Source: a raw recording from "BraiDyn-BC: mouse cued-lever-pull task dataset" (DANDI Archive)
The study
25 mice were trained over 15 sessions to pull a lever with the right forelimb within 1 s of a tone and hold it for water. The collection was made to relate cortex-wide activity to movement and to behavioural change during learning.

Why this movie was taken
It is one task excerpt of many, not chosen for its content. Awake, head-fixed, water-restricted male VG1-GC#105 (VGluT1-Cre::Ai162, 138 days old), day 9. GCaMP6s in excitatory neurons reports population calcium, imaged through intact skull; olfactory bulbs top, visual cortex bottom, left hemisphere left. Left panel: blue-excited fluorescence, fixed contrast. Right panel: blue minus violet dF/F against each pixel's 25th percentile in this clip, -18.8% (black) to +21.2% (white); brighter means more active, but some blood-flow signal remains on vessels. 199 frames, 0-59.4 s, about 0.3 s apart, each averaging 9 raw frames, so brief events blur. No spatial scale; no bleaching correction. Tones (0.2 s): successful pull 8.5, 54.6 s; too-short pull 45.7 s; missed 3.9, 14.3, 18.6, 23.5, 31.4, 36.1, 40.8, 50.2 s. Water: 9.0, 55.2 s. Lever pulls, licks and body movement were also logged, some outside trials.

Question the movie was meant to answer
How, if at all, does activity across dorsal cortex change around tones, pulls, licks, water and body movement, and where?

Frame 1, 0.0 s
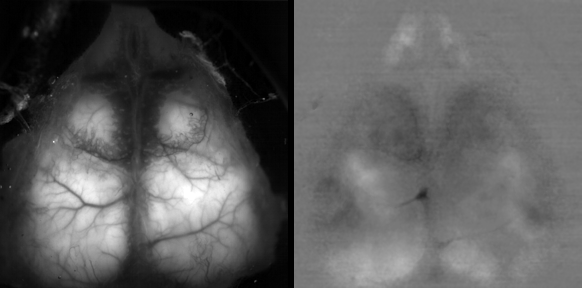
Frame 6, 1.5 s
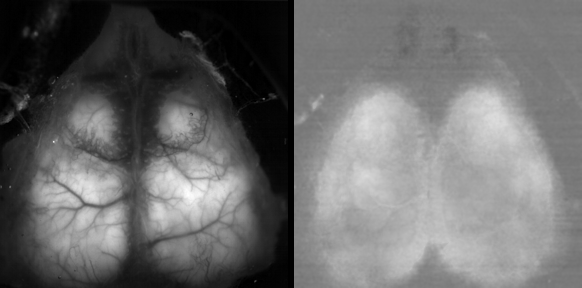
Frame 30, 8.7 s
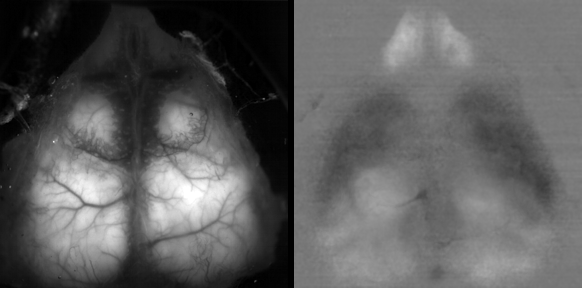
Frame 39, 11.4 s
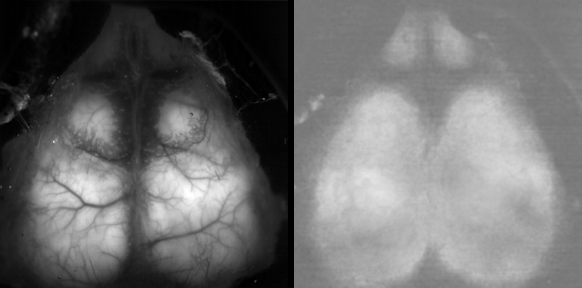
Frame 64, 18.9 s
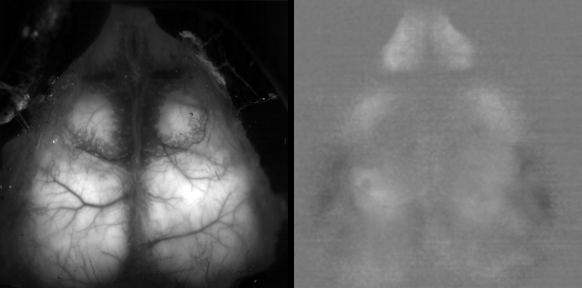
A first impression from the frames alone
Corrected signal falls, not rises, in limb and visual cortex during movement, so the sign of the recording may be inverted. Seen: limb somatosensory, parietal and visual cortex go to the bottom of the display at 20.1-20.4 and 23.7-24.6 s, when the mouse moves most. They sit high at rest (1.5, 11.4, 40.5, 57.6 s). Established: movement usually raises excitatory population calcium across dorsal cortex. Earlier notes: the raw image is unusually dim and its changes lag the other channel. Inference: exchanged channels explain this better than cortex-wide silencing. True suppression or a dominant blood signal is not excluded. Every other finding here uses the reversed sign.

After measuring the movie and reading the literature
Colour channels look swapped, so activity appears inverted
In this one recording (1 of 6 examined) the limb and visual cortex seem to go quiet when the mouse moves, but the dim image and the timing of the signals indicate that the calcium and blood-reference channels were exchanged, so the activity is displayed upside down.

The test that would settle this, the LED pulse record, was not available, and one optical check, vessel contrast, did not support the conclusion. The case below rests on brightness and dynamics.

When a mouse moves, excitatory activity usually rises over much of dorsal cortex (established; see). In this movie the opposite is displayed. Limb and visual cortex fall by 7 to 18% at 20.1–20.4 and 23.7–24.6 s and lie at +7 to +16% in the quieter frames cited. Over the minute the display runs against the body sensor (limb r=−0.87, visual −0.80; 0 of 29 shifts matched) and does so without the strongest bouts. The first reader's observation is right.

The biology it suggests is very probably not. In 5 of 5 other movies, two from this mouse, limb and visual cortex correlate positively with movement, though in the day-0 movie this rests on one bout.

Three features of the signal point to exchanged channels. The panel labelled blue is only 14–16% as bright as the same brain on two other days, although the authors report no degradation across sessions. It is slow and small, while the labelled-violet signal, reconstructed by subtraction, is fast and large: 4 of 4 regions here, against the reverse in 20 of 20 regions of the other five movies. It also dips about a second after labelled violet rises, as blood absorption follows activity; in those 20 of 20 regions violet follows blue instead. The displayed signal is skewed downward here and upward in all 20.

The movement map is the negative of the animal's day-13 map (r=−0.96, beyond 29 of 29 shifts), but the day-0 match is not beyond chance and is dropped.

Suppression, a dominant blood signal or a weak lamp could each imitate one feature; none puts calcium-like dynamics into the violet channel. Averaging, baseline and excerpting were the same in the five normal movies. Brightness is steady, so the order did not visibly flip inside the clip. I put exchange at about 0.95, for this clip only. Its cause, whether in the deposited file or in making this movie, and its extent in the session are untested.

The record and the passages read in the paper do not mention it. Since the paper regresses violet out of blue, ready-made traces from the same stacks would keep blood signal and lose calcium (inference). This is a useful data warning of little biological interest. Observations from this movie should be read with reversed sign; the zero level then moves from roughly the 25th to the 75th percentile.

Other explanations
1. Genuine suppression during movement (about 0.01). For: the negative correlation is real [17]. Against: it would not dim the image sevenfold, nor exchange the speed, lag and skew of the channels (4 of 4 ROIs) [12, 28].
2. Correct order, blood signal dominant or over-subtracted (about 0.015). For: blood absorption darkens fluorescence after activity; vessel contrast did not single out violet [12]. Against: the fall comes mainly from a rise of the subtracted channel (r with the right panel −0.86 to −0.93 in limb and visual cortex) [10], which is faster and leads the left panel by 0.9–1.2 s [28]; a blood reference should lag.
3. Weak blue lamp, labels correct (about 0.01). For: dim left panel. Against: dF/F does not depend on lamp power, and this cannot put fast calcium-like signal in the violet channel [28].
4. Partial mixing from mistimed exposures, or a flip inside the clip (about 0.015). Against: brightness steady to 3.1% a frame [12]; fast leakage into the left panel only 0.05–0.10 [28].
5. Clipping, bleaching, repeated frames or averaging: not supported [8, 12, 17]. The percentile baseline, 9-frame averaging and one-minute excerpt were the same in all 6 movies, and 5 are normal; averaging could hide very brief order errors. The unscaled subtraction can exaggerate size but cannot make the left panel dim and slow.

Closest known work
Nearest: PMC12307678 (opened), the same dataset; reports cortical activity synchronous with movement and violet-based correction. What is left as new is only the warning that one session, as shown, has exchanged channels.
PMC8324299 (opened at passages): alternating 470/405 nm imaging, widespread movement-related activity. Same method and expected sign; no exchange.
PMC12119086 (opened at passages): activity-independent GFP changes with locomotion and vision through blood; GFP rose about 1% at locomotion onset in two-photon imaging, much smaller than here. Relevant to the blood rival; no exchange.
PMC8285666 (not opened; abstract): true, transient, local suppression of orofacial cortex in a delayed-lick task; differs in place and extent.
PMC13738511 (opened, abstract text only): mouse cortex-wide imaging with lever pulls; whether it uses this dataset could not be seen.
A search for reported channel or frame-order errors returned nothing relevant.

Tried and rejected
Against the reading: vessel contrast is not higher than on days 13 and 0 (slopes 0.84, 0.79) [12].
Map match is weaker than it looks: shifted controls range −0.90 to +0.89 for day 13, because one spatial pattern dominates. Day 13 (−0.958) beats 29 of 29 shifts, but the day-0 match (−0.787) does not (9 of 29 shifts as large in size) and is not used as evidence [28].
Frontal cortex: not significant here (r +0.22; 12 of 29 shifts as large), and mice differ (−0.52 to +0.84) [17].
Lag by largest absolute correlation gave slow positive peaks in day-13 frontal and right visual ROIs (+1.5 to +2.1 s, r +0.41 to +0.56) [10]; a check takes the most negative peak within ±1.5 s, where day-13 right visual is weak (−0.29), and mouse #52 visual peaks sit at the window edge (−1.5 s).
Fast-power fraction across mice: mouse #52 also has slow blue signals (2–3%) [12]; step size used instead.
Olfactory bulb: the violet reconstruction is unusable because dim pixels are damped (left and right correlate 1.00 on day 13) [10].
ROI boxes were set on this mouse and reused unchanged for three other mice, so area names there are approximate.

